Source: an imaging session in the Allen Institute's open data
# The cells that fire on a blank screen: two populations take turns in mouse visual cortex

A high-contrast moving grating is the classic way to excite the visual cortex. In the upper layers of this mouse's primary visual cortex, it suppressed about one cell for every two it excited. Nearly a quarter of the active excitatory neurons did most of their firing on the blank grey screen between gratings. When the mouse rested between runs, after the first few minutes, the losses outweighed the gains at three of four sites, and gratings left the population slightly quieter than grey did. Gratings changed which cells were firing. Whether they also raised the total depended on what the animal was doing.

The two groups had different strengths. Cells excited by gratings were better at reporting which grating was on the screen. Cells that preferred grey were better at reporting whether the mouse was running.

## The circuit and the experiment

Layer 2/3 of primary visual cortex receives visual input largely through layer 4 and sends its output to deeper layers and other cortical areas. Its pyramidal cells fire sparsely, under strong control from inhibitory interneurons. Parvalbumin cells inhibit them near the cell body, somatostatin cells inhibit their dendrites, and VIP cells can release them by inhibiting the somatostatin cells.

The mouse, a 134-day-old female, expressed the calcium indicator GCaMP6f in upper-layer excitatory neurons of the Cux2 line. A two-photon microscope followed four sites, each 400 micrometres wide, at nominal depths of about 150 and 250 micrometres, nearly eleven times a second. The mouse was head-fixed on a disc and had no task. She ran for about two thirds of the grating period, typically at 45 cm/s.

Ten minutes of small grating patches showed where each site looked. Two looked near the middle of the screen and two towards opposite sides, spanning about 60 degrees in all. Then came 1,500 large drifting gratings at 80% contrast, each lasting one second and followed by 1.25 seconds of grey (size and grey are assumed from the standard protocol). Four orientations, five stripe widths and five drift rates made 100 different gratings, each shown 15 times. A last minute passed with no gratings. The tissue responded within a tenth of a second of grating onset, with the same timing throughout.

Activity is counted here in transients, brief calcium rises well above the noise that probably mark bursts of spikes. Of 961 cells, 735 produced at least 20 transients in the 68 minutes and are called active.

## Nearly a quarter of active cells prefer grey

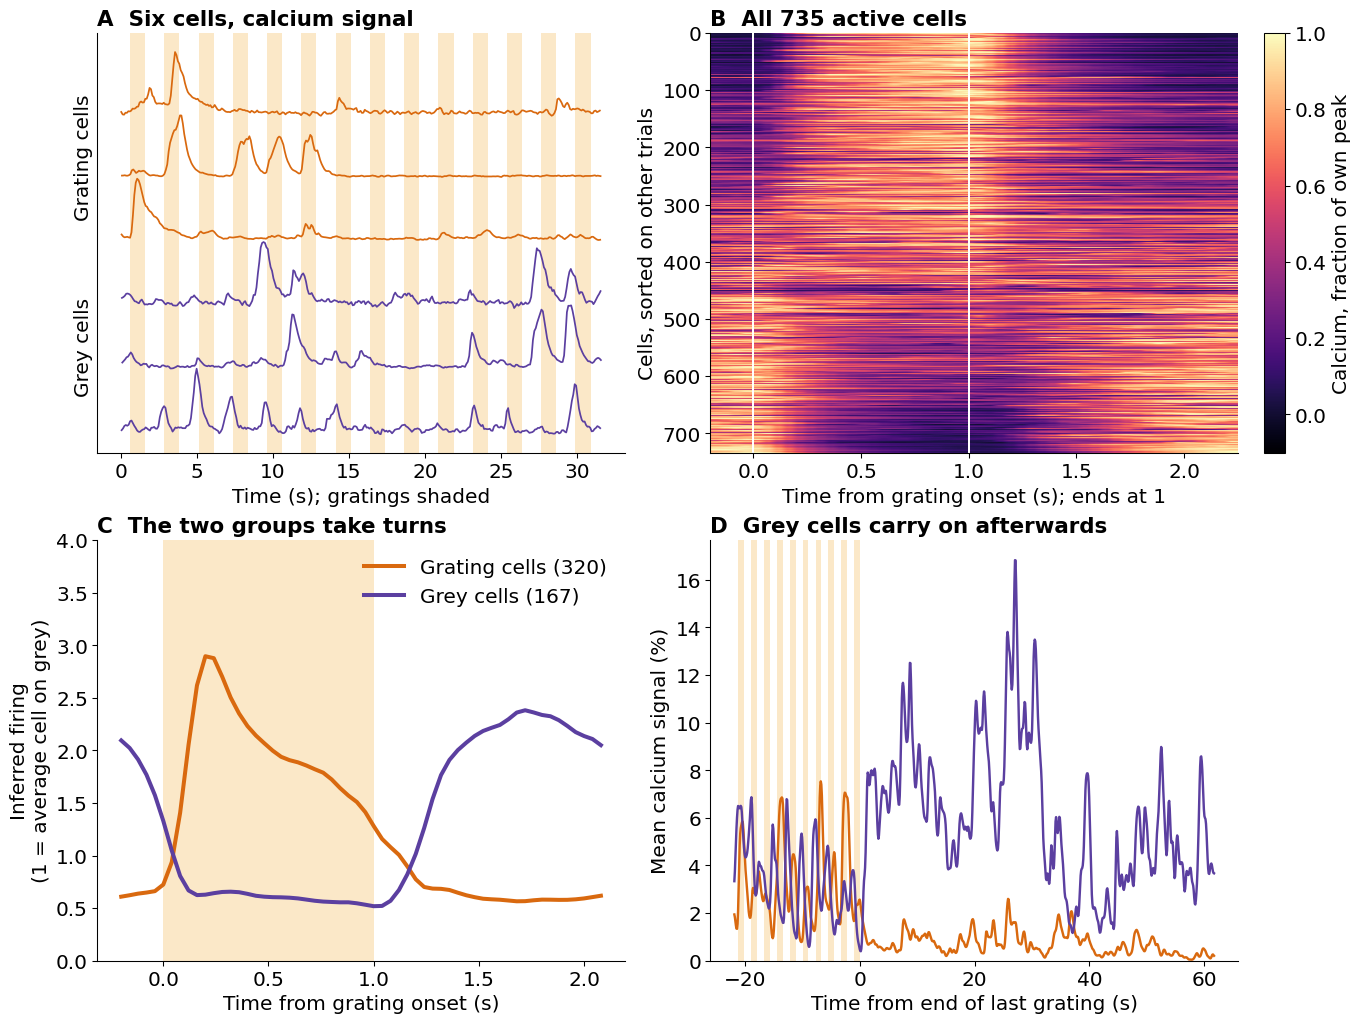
Of the active cells, 320 (44%) fired significantly more during gratings than between them. These "grating cells" averaged 3.5 transients per minute on gratings and 0.8 on grey. Another 167 (23%) were almost their mirror image. These "grey cells" averaged 3.6 per minute on grey and 0.8 on gratings (panels A to C). The remaining third had no overall preference, although many responded to particular gratings. The two groups are the ends of a continuum.

The preference belonged to the cell. Of grey cells identified from half the trials, 96 to 98% also preferred grey in the other half. Their share stayed between 18 and 25% under different ways of measuring activity and of removing the glow of the surrounding axons and dendrites, and was still 11% in raw fluorescence with that glow left in. They matched grating cells in size, resting brightness and transient duration, and were mixed among them with no local clustering. They appeared at all four sites, making up 31, 29, 22 and 12% of active cells from one side of the screen to the other.

Some grey cells could be excited by the right stimulus. About 20 to 40, depending on the test, had a particular grating that drove them above their grey rate. Fifty-eight were sensitive to the position of a small patch, and 39 of those were excited by patches in their site's part of the visual field. These may be ordinary visual neurons that a large pattern shuts down through surround suppression. For most grey cells, no effective stimulus was found.

Neurons suppressed by contrast are classically reported as 1 to 5% of visual neurons. The shares are hard to compare, because the loss of rare events takes many trials to detect: with 120 trials instead of 1,500, only about 4% of active cells qualified here. In mouse visual cortex, Millman and colleagues (2020) found such suppression common in VIP cells and rare in excitatory cells, although many layer 2/3 pyramidal cells preferred faint gratings to strong ones. The grey cells may be that same low-contrast population. Contrast was not varied here, so this is a guess.

## Grey cells are released when the grating ends

The calcium signal of grey cells climbed through each grey interval and peaked just as the next grating arrived. Because gratings came on a fixed beat, this looks like anticipation. VIP cells show similar ramps between familiar images (Garrett and colleagues, 2020).

Recovery from suppression is a simpler explanation. The rate at which grey cells began transients recovered halfway about 0.25 seconds after a grating ended and was level from about 0.5 seconds. Their calcium kept climbing, more than its lingering alone would predict, so the bursts themselves may go on building. Inferred firing either levels off (panel C) or grows by about half again, depending on the method. The method in panel C discounts firing just before a silence, so both curves sag too early. The calcium of grey cells fell only once the next grating had arrived, within about a tenth of a second. Grating cells, for comparison, peaked 0.2 seconds after onset and began about a third fewer transients later in the grating.

Grey cells also needed no rhythm. They produced 3.2 transients per minute in a ten-second pause before the first large grating. In the minute after the last one they produced 3.0, against 3.3 in the preceding grey intervals, and their calcium averaged more than at the top of the ramp (panel D). A brief rebound from inhibition would not last that long. True "off" responses, a distinct burst within 0.35 seconds of a grating's end, appeared in only 20 cells, or 3%.

Grey cells therefore seem to have a standing drive that patterns interrupt, although a fixed beat cannot rule out anticipation. This agrees with Huang and colleagues (2026), who varied stimulus timing and concluded that such ramps in passive mice reflect recovery from the last stimulus rather than prediction of the next.

## At rest, a grating swaps the active cells without adding activity

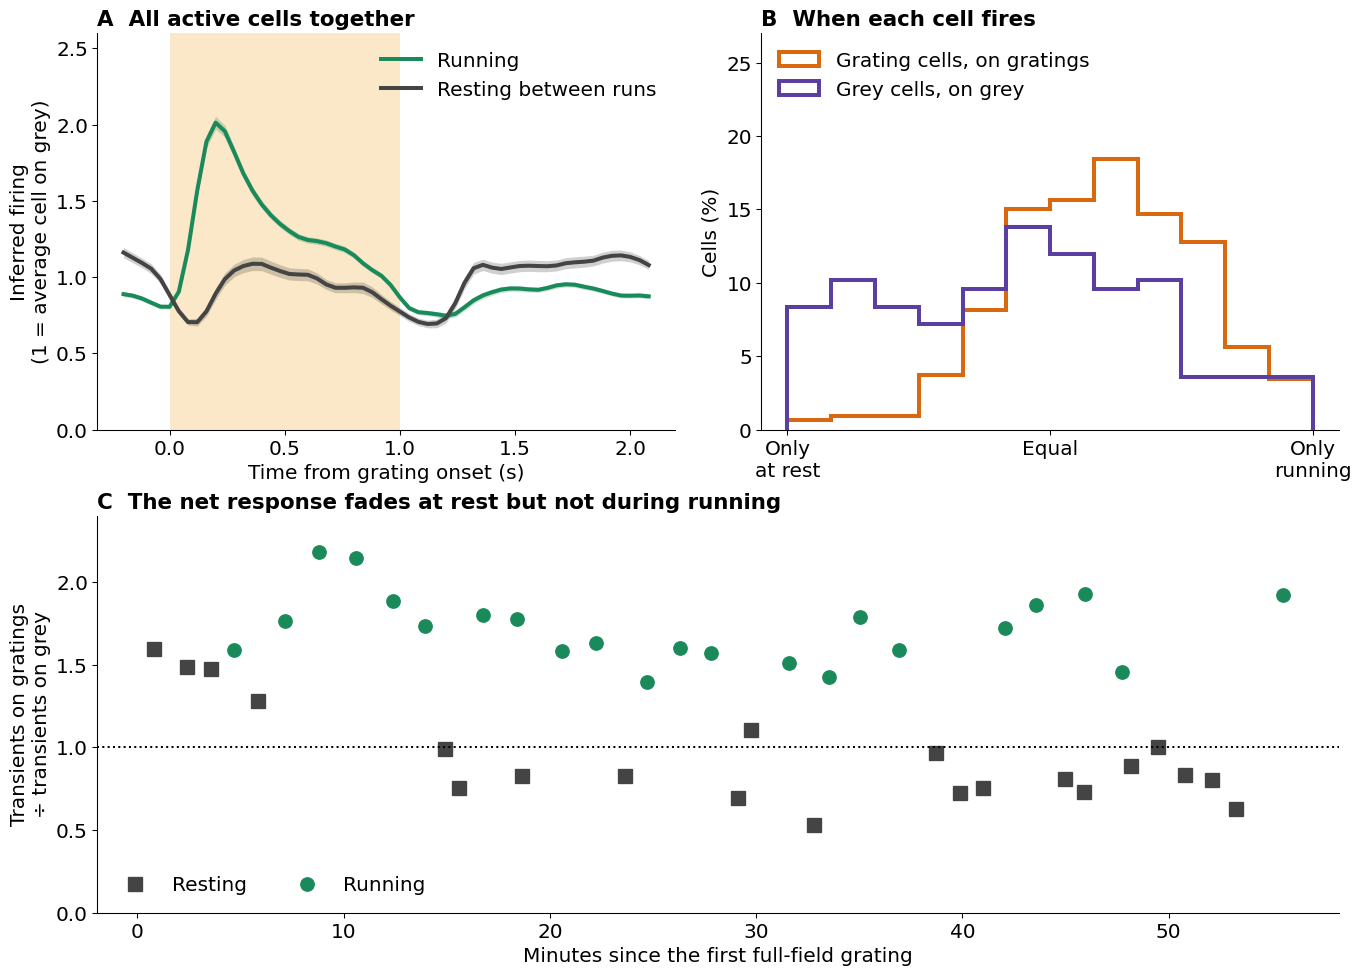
While the mouse ran, active cells averaged 2.24 transients per minute on gratings and 1.31 on grey, a ratio of 1.71 (95% interval 1.63 to 1.79). While she rested between runs, they averaged 1.56 on gratings and 1.86 on grey, a ratio of 0.84 (0.76 to 0.92). Compared with these pauses, running thus raised activity on gratings and lowered it on grey. The sharp onset response seen during running was replaced at rest by a brief dip (panel A).

The resting cortex still registered the grating. The set of cells that were active distinguished grating from grey in 98% of resting intervals. A measure that only summed the activity of these cells would have missed most of what happened.

The ratio was lower in each of 17 pauses than in the running around it. Arousal, as far as the pupil shows it, did not explain this. At roughly matched pupil sizes the ratio was 1.59 during running and 0.89 at rest.

Two observations limit the result. The site with the fewest grey cells kept a net response at rest, with a ratio of 1.42, while the other three fell to between 0.54 and 0.78. And during the first three minutes of gratings the mouse sat still, yet the ratio was 1.56. It was about 1.3 in a pause at six minutes and mostly below 1 from fifteen minutes onward (panel C). Over all rest, early and late, it was 0.94, indistinguishable from 1. Most of the change with time came from the grey side: resting activity on grey rose by about half, while that on gratings fell by about a sixth. The running ratio changed little, from 1.78 in the first hundred running trials to 1.67 in the last hundred.

Running is known to weaken surround suppression (Ayaz and colleagues, 2013), which would favour responses to large gratings. The usual explanation is that VIP cells inhibit somatostatin cells, though somatostatin cells can themselves become more active with running (Pakan and colleagues, 2016). The time course here suggests an added possibility: repeated gratings shift the resting circuit towards firing on grey, and running overrides the shift. Alternatively, rest after prolonged running may be a different brain state from the earlier rest, which followed only a minute's run. One session cannot separate the two.

## Running and rest recruit different grey cells

Running mostly pushed grating cells in one direction. It significantly increased the grating activity of 106 and decreased that of 20, and the median cell fired 1.6 times as often. Grey cells split (panel B). Fifty-five fired significantly more at rest and 28 more during running, while the other half showed no clear preference. In 63 of the 167, the rates in the two states differed more than threefold.

The extremes were close to switches. One grey cell produced 44 transients per minute of grey during running and 5 at rest. Another in the same field produced 1 during running and 28 at rest. Gratings silenced both almost completely.

These preferences held between the earlier and later parts of the session, with a correlation of 0.64. Movement of the brain is an unlikely cause, because a cell's preference was unrelated to any change in its resting brightness during running. The same blank screen was therefore accompanied by different ensembles in the two states. A plausible mechanism is that grey cells are driven by motor or neuromodulatory inputs, some active in running and some in rest, and that visual inhibition can veto either kind.

## The gratings that silence most excite least

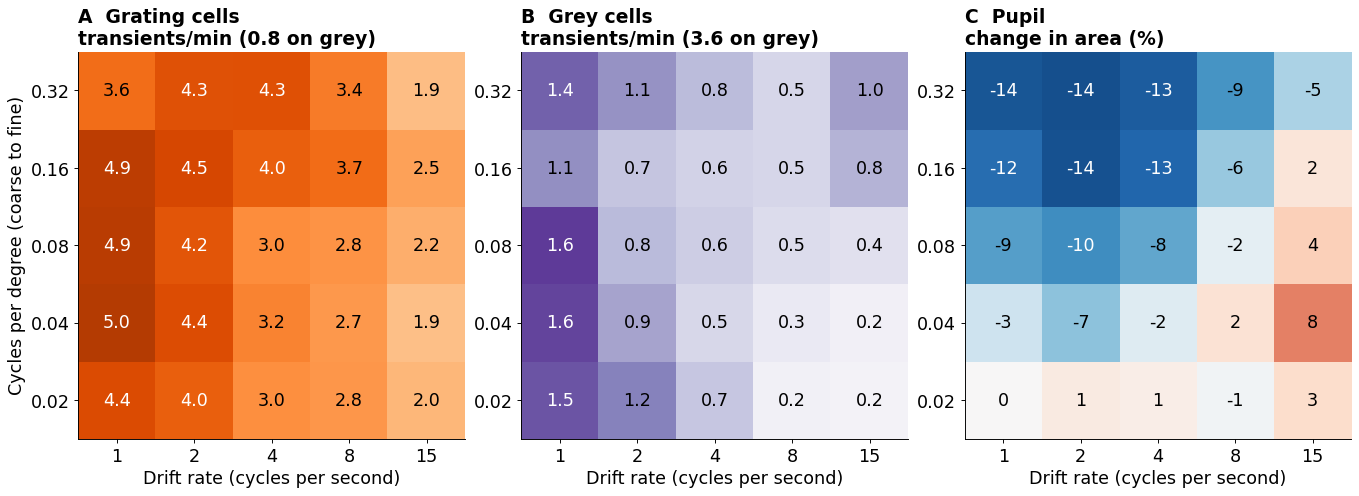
Grating cells preferred slow drift. Their mean rate fell from 4.6 transients per minute at one cycle per second to 2.1 at fifteen, while stripe width made little difference to the average (panel A). If their firing recruited the inhibition that silences grey cells, slow gratings might be expected to silence grey cells best.

The opposite happened (panel B). Coarse gratings, with stripes repeating every 25 or 50 degrees, cut grey-cell firing by 58% when they drifted at one cycle per second. At eight or fifteen cycles per second they cut it by 94%, to 0.2 transients per minute, and 118 of the 167 grey cells produced no transient in any of those 240 presentations. Yet the fast versions drove grating cells only half as well as the slow ones. Across the 25 combinations of width and rate, the two groups rose and fell together, mainly with drift rate, with a correlation of 0.70.

One site provided a natural test. It looked about 35 degrees to one side and had a taste for speed: 41% of its well-tuned cells preferred the two fastest rates, against 18 to 23% elsewhere. There, coarse fast gratings doubled the firing of grating cells relative to coarse slow ones, whereas at the other three sites they lowered it. Grey cells were silenced more deeply at all four sites, whichever way their neighbours went.

The depth of the silence therefore does not simply follow the firing of nearby pyramidal cells, but it need not measure inhibition alone. Coarse slow gratings cut grey-cell firing by only 30% at each cell's best orientation and by nearly 80% at its worst, as if tuned excitation like that of their neighbours broke through. The suppression itself could come from feedforward inhibition through parvalbumin cells that respond well to fast, coarse patterns. It could also reflect the withdrawal of input from retinal and thalamic neurons that are themselves suppressed by contrast. Neither was recorded.

## The pupil and the legs have their own tuning

The gratings also acted on the animal. The finest stripes shrank the pupil's area by 11% within about a second, whereas the coarsest changed it by only 1%. Fine, slow gratings worked best, at 12 to 14% (panel C). The constriction was similar during running and rest, which points to a visual reflex more than to a change in arousal, though small changes in screen brightness cannot be excluded.

The legs responded to different gratings. Within about half a second, stripes of intermediate width slowed a run of 45 cm/s by about 7 cm/s. The coarsest slowed it as much but took a full second, and the finest slowed it by less than 2 cm/s. The different tuning hints at separate pathways for the two reactions.

Neither reaction accounts for the grey cells. Their deepest silence came with gratings that did not constrict the pupil, and their rate in the following grey interval was 3.5 to 3.8 per minute whatever the stripe width had been.

## Rare events, and how many cells it takes to read them

The median cell produced 0.9 transients per minute, and the busiest 17% of cells produced half of all transients. A typical transient raised fluorescence by 44% and stayed above half its height for about half a second. One in a hundred exceeded 400%, and the largest tenth carried 47% of the summed signal. An average grating was accompanied by a transient in only 25 of the 961 cells. Although 77% of active cells distinguished among the gratings, the median such cell answered its best grating on just one presentation in three. The likely cause is a high threshold, which lets only well-matched input trigger a burst, together with an indicator that misses many single spikes.

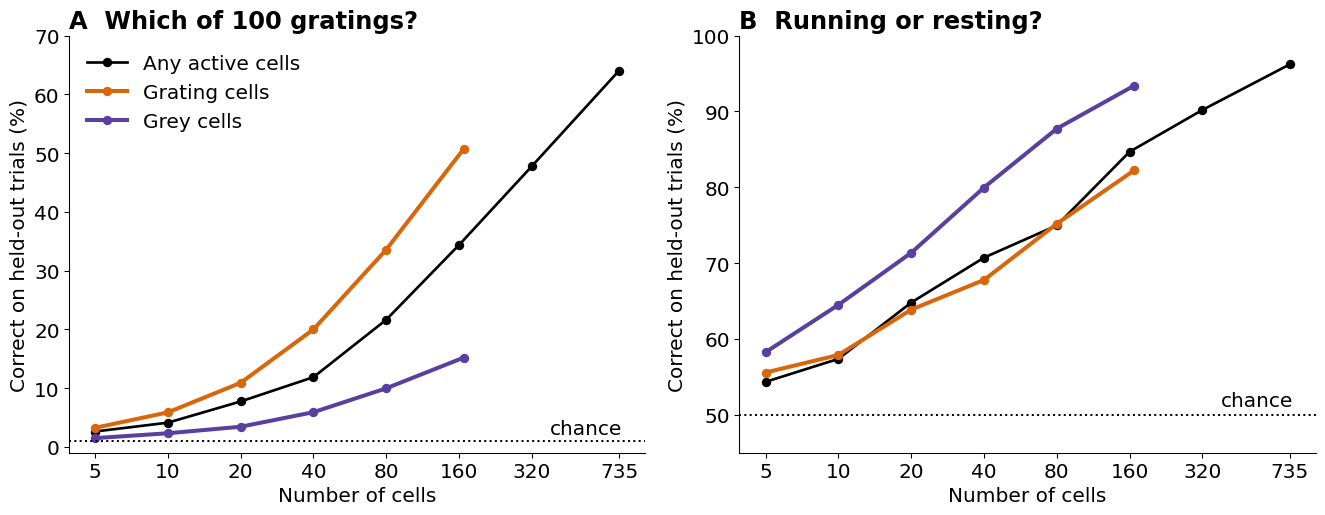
With events this rare, information accumulated slowly across cells. On held-out trials, the transients of 40 random active cells identified which of the 100 gratings had appeared about 12% of the time, against 1% by chance. With 160 cells this reached 34%, and with 735 it reached 64% and was still rising (panel A). Running speed, pupil size and eye position together managed only about 2%. Orientation alone, one of four, was read correctly on 49% of trials from 40 cells and 72% from 160. With all cells and equal numbers of trials, it was read on 95% of running trials and 75% of resting ones. Such a benefit of running is known across mouse visual areas (Christensen and Pillow, 2022).

Both groups carried both kinds of information, in different amounts. A set of 167 grating cells identified the grating on 51% of trials. The 167 grey cells managed 15%, and about half of them distinguished among gratings. For running versus rest the order reversed (panel B). The grey cells were right 93% of the time against 82% for grating cells, an advantage owed largely to about 20 strongly state-dependent cells. Grating cells are also handicapped here because each fires for only a few gratings, whereas grey returns on every trial.

## What this session can and cannot say

In this one mouse, grey was an active condition for the upper layers, with its own cells and its own dependence on behaviour. Treating it as a neutral baseline would hide that. A tempting guess is that the layer reports the animal's state when the scene is empty and hands over to visual cells when a pattern appears. Whether any downstream area uses the signal in that way is unknown.

Depth remains unresolved. At three sites, the median cell in the nominally deeper plane produced 1.2 to 2.7 transients per minute, against 0.3 to 0.4 in the shallower plane. But two of those shallower planes were noisier, and the fourth site's "deep" plane held so few cell bodies that the depth order itself is in doubt.

Cell identity rests on the genetic line. Five exceptionally bright, filled cell bodies had transients that decayed two to three-and-a-half times more slowly than usual, and at least four of them preferred grey. They may be stray interneurons or cells overloaded with indicator, and they are left out of all the counts above. The 167 grey cells had ordinary brightness and ordinary transients, and are most likely pyramidal neurons.

